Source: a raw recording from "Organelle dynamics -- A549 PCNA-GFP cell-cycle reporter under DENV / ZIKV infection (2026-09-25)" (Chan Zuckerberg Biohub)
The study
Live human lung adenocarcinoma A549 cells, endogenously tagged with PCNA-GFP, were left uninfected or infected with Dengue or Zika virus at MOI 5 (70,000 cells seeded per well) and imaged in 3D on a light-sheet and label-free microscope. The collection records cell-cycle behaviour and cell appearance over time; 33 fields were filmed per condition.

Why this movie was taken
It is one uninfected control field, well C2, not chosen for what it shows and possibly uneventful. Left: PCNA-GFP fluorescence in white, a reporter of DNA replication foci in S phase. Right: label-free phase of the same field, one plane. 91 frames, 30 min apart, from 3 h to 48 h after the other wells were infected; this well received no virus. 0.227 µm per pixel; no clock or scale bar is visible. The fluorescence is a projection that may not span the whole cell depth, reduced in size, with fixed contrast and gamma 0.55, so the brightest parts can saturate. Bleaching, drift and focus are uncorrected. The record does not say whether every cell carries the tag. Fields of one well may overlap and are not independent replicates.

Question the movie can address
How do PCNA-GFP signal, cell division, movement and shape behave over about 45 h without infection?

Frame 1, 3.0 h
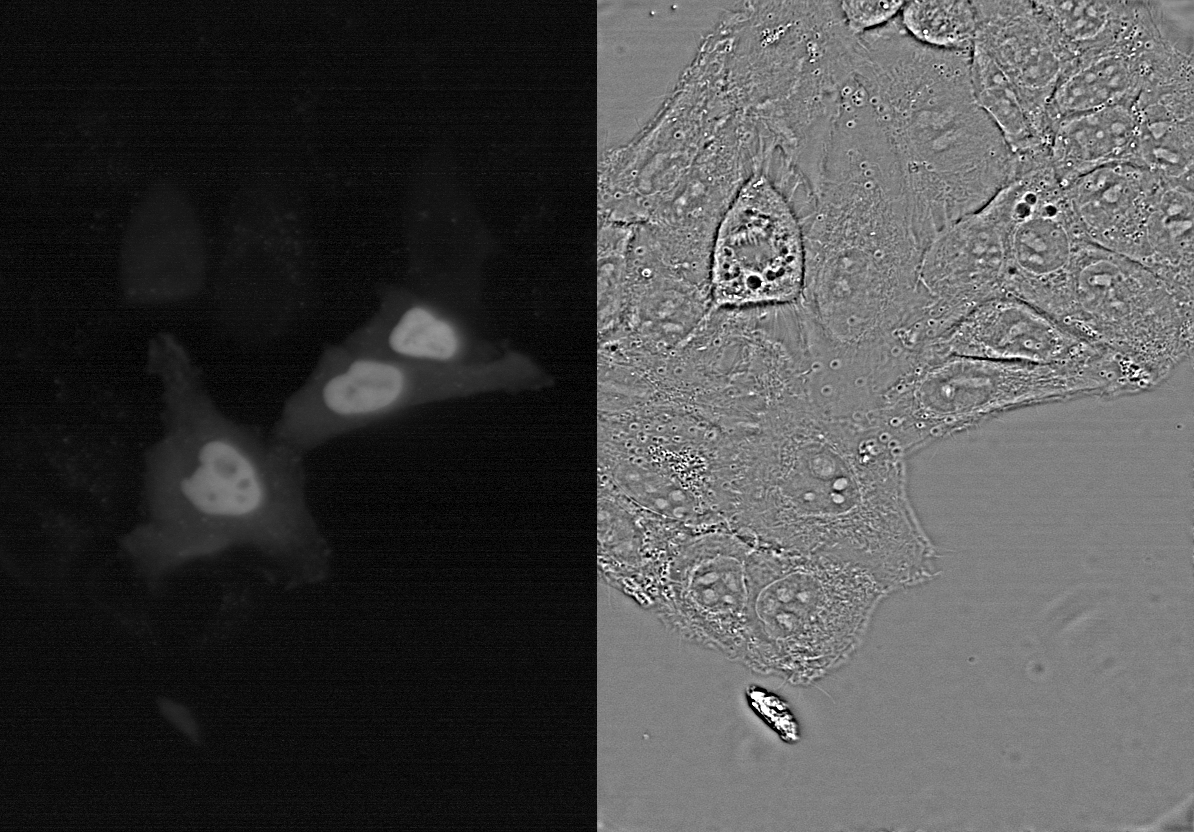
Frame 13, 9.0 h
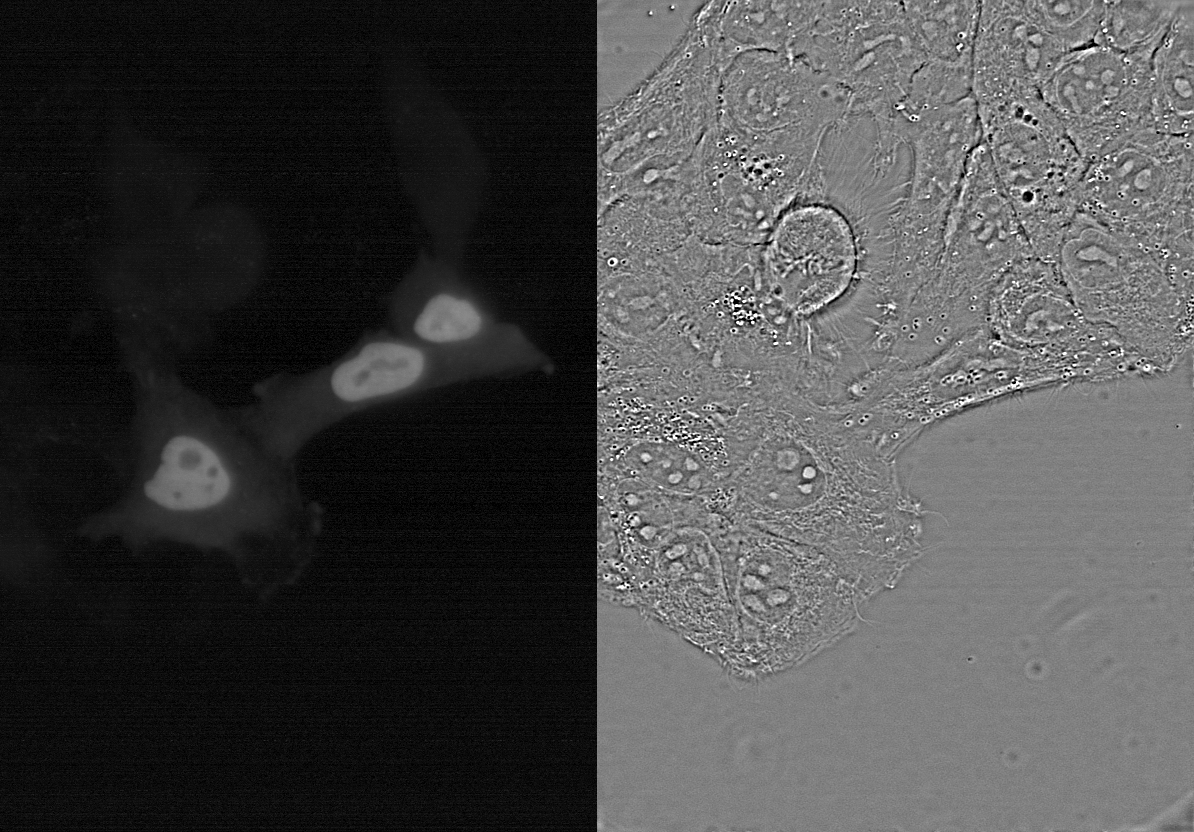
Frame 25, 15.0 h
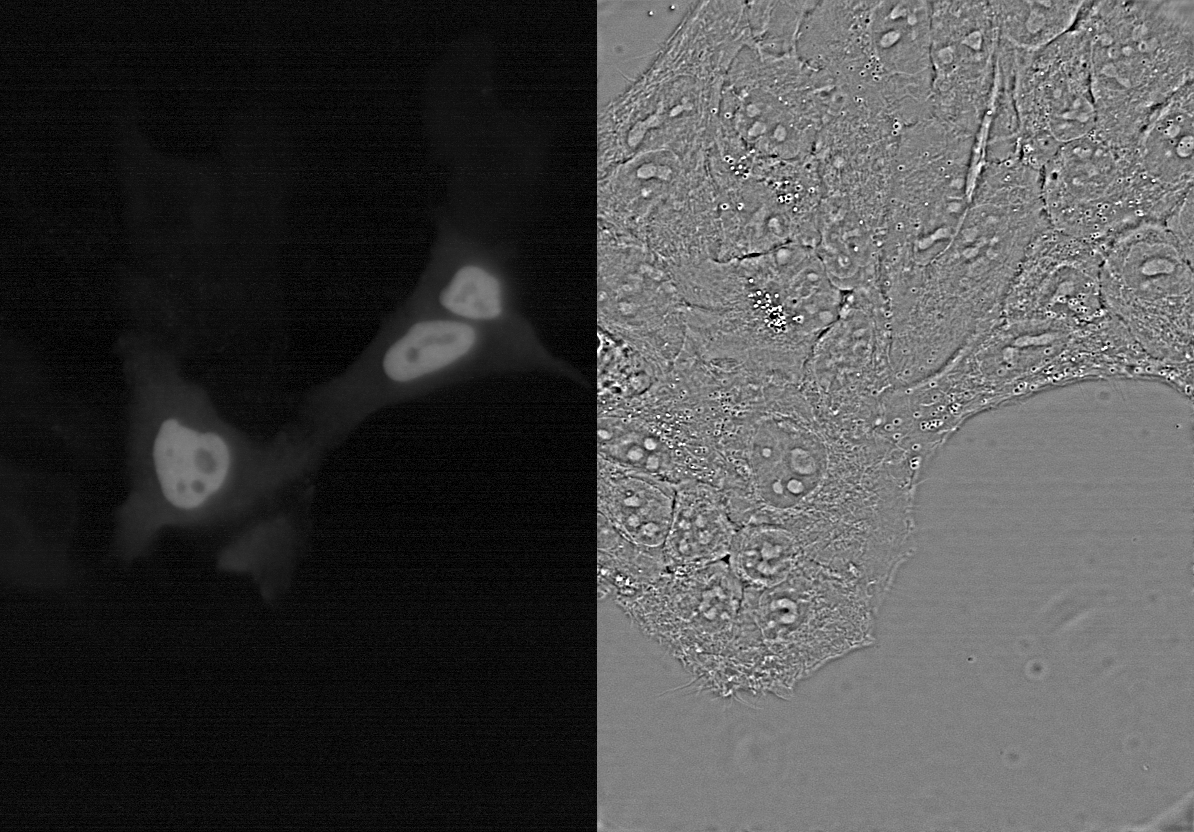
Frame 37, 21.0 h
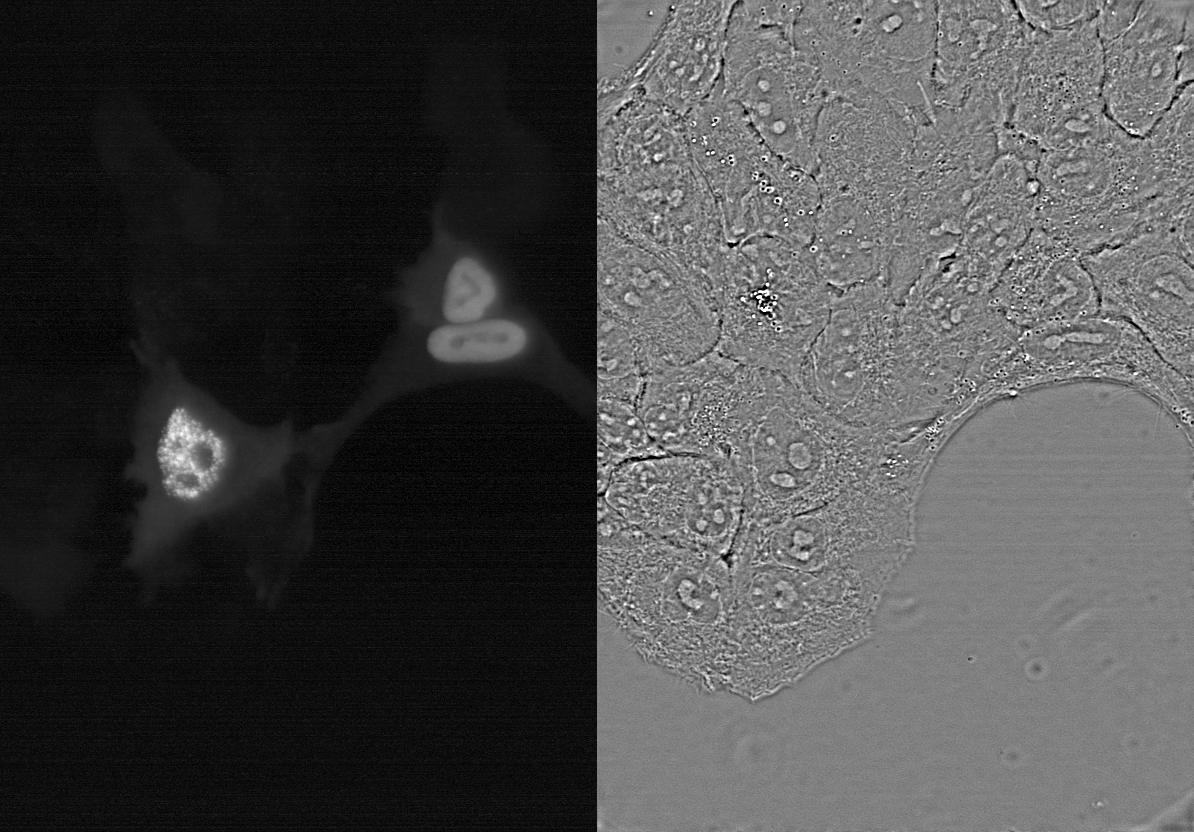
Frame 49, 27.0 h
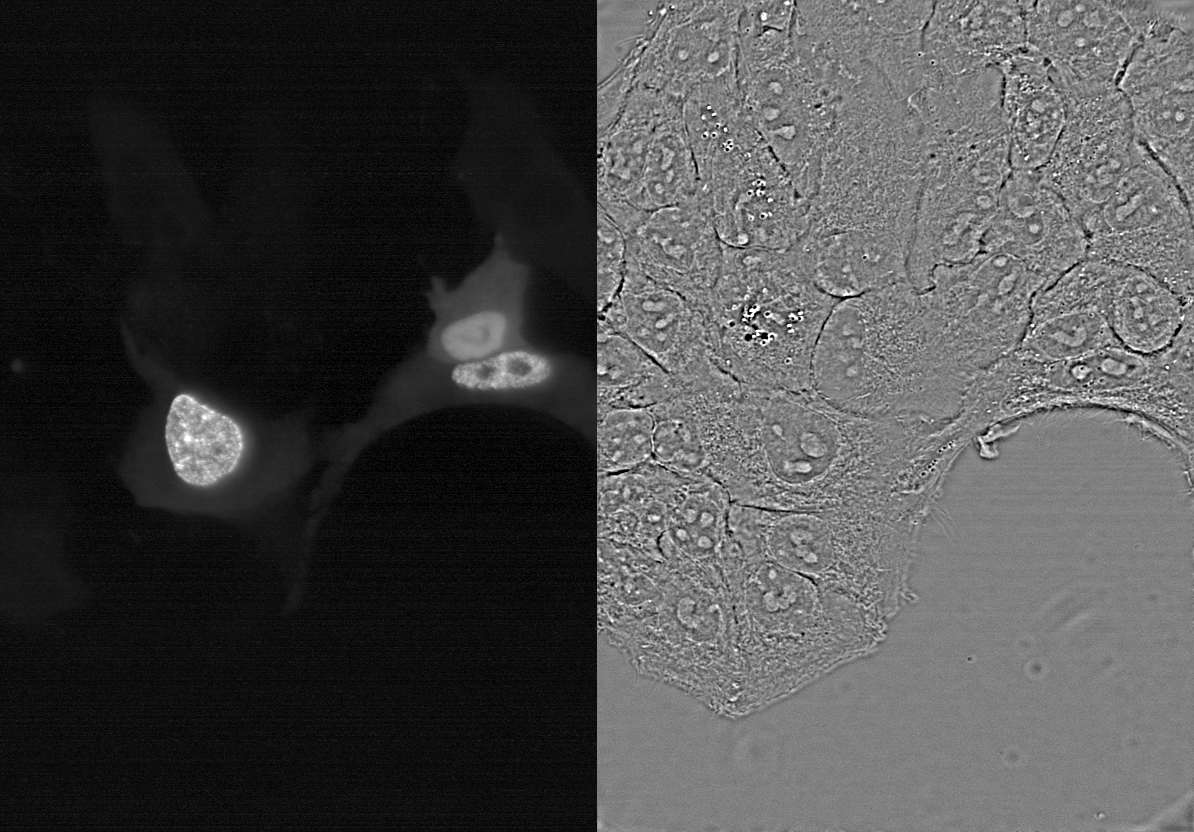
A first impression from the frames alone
Tagged cells seem to cycle more slowly than the untagged cells beside them. Lower, middle and upper tagged nuclei stay undivided from 3 h until 36.5 h, 42.5 h and beyond 48 h. Their intermitotic times therefore exceed about 33, 39 and 45 h, because their births precede the movie. Meanwhile, three tagged cells became five, while many untagged cells divided. At the lower tip, cells round at 10-13 h and again at 30-33.5 h, which would be about 20 h if these are the same lineages (not tracked). PCNA-GFP could burden replication, tagged cells could suffer more light damage, or three slow cells could be chance. A fitness cost could also help explain why tagged cells are a minority. Against it, the notes record two tagged daughters in a sister field starting S phase 4-5 h after division.

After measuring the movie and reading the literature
Three glowing cells paused; tag effect not shown
Three PCNA-GFP cells in this field divided late because they waited a long time before copying their DNA, but most tagged cells whose birth was filmed early in neighbouring fields divided in 22-25 h and some untagged cells took 27-38 h, so the movie does not show that the tag slows cells, though a small effect cannot be excluded.

Not testable here, so said first: no marker shows untagged S phase, the founders' births precede the movie, and there is no low-light or passage control. The cause of the slow cells is therefore untested, and all fields come from one well.

The first reader saw three PCNA-GFP cells that hardly divided beside untagged cells that did, and suggested that the tag slows the cycle.

The three cells are as described: one rounds at 36.5 h, one at about 43 h, one not by 48 h. In 3 of 3, PCNA is diffuse from the first frame until foci appear at 20.5, 25.5 and 29 h; foci then last about 12.5, 15 and 17.5 h. Much of the excess is a long wait before replication.

Four of four untagged tip daughters cycle in 20-23 h. But four other untagged daughters in the same field take 26.5-37.5 h. The comparison in the finding drew on the quick half of the untagged cells.

Elsewhere in the well, 7 of 11 tagged daughters followed long enough divided in 22-24.5 h. The other four, all in field 0159, were undivided after 31-34.5 h. In that field the one untagged lineage that could be followed also stayed undivided for at least 36 h. By 31 h, 7/11 tagged and 6/9 untagged cells had divided (p=1.0; log-rank p=0.73, or 0.33 with later births).

Some measurements lean the other way. A further tagged founder in 0159 did not divide in 45 h. Adding the founders, which were chosen for being slow, gives p=0.053-0.09, and 0.03 in an earlier version. With related cells and small samples, a mild tag effect cannot be excluded; general slowing is not supported.

Projection and display are unlikely to produce the result: timing rests on rounding and foci, seen in separate channels. They could hide faint tags, so 'untagged' means no bright nuclear GFP, and saturation blurs the last S-phase exit. Time steps of 30-60 min add up to about an hour.

The likeliest reading is ordinary heterogeneity, some cells pausing in G1 or G0. Calling it quiescence is inference. The nearest paper, PMC11876327, reports p21-dependent quiescence in A549 PCNA-reporter cells, about 21% CDK2-low after mitosis. A U-2 OS line with green-tagged PCNA proliferated like its parent (PMC12176655). What is left as new is only an inconclusive side-by-side comparison. The record has no paper. I score it low.

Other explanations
1. Tag burden (GFP on PCNA lengthens G1 or S). For: tagged S phases of about 12.5-17.5 h look long; slow tagged tail; p=0.053-0.09 once the selected founders are added. Against: 7 of 11 tagged daughters cycle in 22-24.5 h, no slower than the untagged median of 24.75 h; a U-2 OS PCNA-mEmerald line proliferated normally (PMC12176655). Untested: untagged S phase, passage competition. About 13%.
2. Light damage selective for GFP cells. For: light effects are known in principle (abstracts only). Against: the founders were already in the diffuse state at frame 1, and fast tagged cells had the same imaging protocol; PMC12176655 saw no detectable phototoxicity, on another microscope. Untested: a low-light control. About 4%.
3. Local conditions or shared ancestry. For: slow tagged cells cluster in the main field and 0159, where an untagged cell is slow too; two founders are adjacent and may be sisters. Against edge position alone: four of four untagged tip daughters at the edge cycle in 20-23 h. About 8% as a separate cause.
4. Tracking, splice or focus artefact: unlikely for the founders (continuous tracks, visible foci, no duplicates). Below 1%.

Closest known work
Nearest: PMC11876327 (opened). A549 mRuby-PCNA cells show p21-dependent spontaneous quiescence, about 21% CDK2-low after mitosis. Same: A549, endogenous PCNA reporter, long variable G1. Differs: red N-terminal tag, clonal line, no comparison with untagged neighbours in the passages read. Left as new: only a small, inconclusive side-by-side comparison of tagged and untagged lineages.
PMC12176655 (opened): PCNA-mEmerald knock-in U-2 OS (53BP1 also tagged), proliferation as parental, no detectable phototoxicity, some films at 30-min intervals. Differs: cell line, population-level controls.
PMC5464964 (opened): endogenous mRuby-PCNA reporter, expressed below the untagged allele with similar kinetics. Other cells.
PMC5364389 (opened): RPE1 mRuby-PCNA 53BP1-GFP, 22% of unperturbed cells enter post-mitotic G1 arrest. Other line.
PMC6039982 (opened): A549 control doubling time 19 h, close to the tip lineages. No PCNA tag.
PMC11311332 (opened): tagged replication proteins, mean cycle 15 h 58 min; no untagged comparison in passages read.
PMC10620154, PMC8718804, PMC12738901 (not opened; search result): light effects in live imaging.

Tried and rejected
Segmentation was used only for founder S-phase texture; after division it merges cytoplasm and nuclei, so no counts come from it. No division rate per cell-hour: untagged nuclei could not be counted reliably as cells entered and left. A granular dim cell in 0159 was dropped as an untagged non-divider, because one visible nucleus becomes two between frames 37 and 43. Untagged mitoses at the top of the main field were not tracked (daughters leave or are ambiguous). Close-ups of the 0159 edge cell's later frames returned no picture, so its division, which a check suggests between frames 79 and 85, is left censored at 36 h and its lack of tag rests on a check.

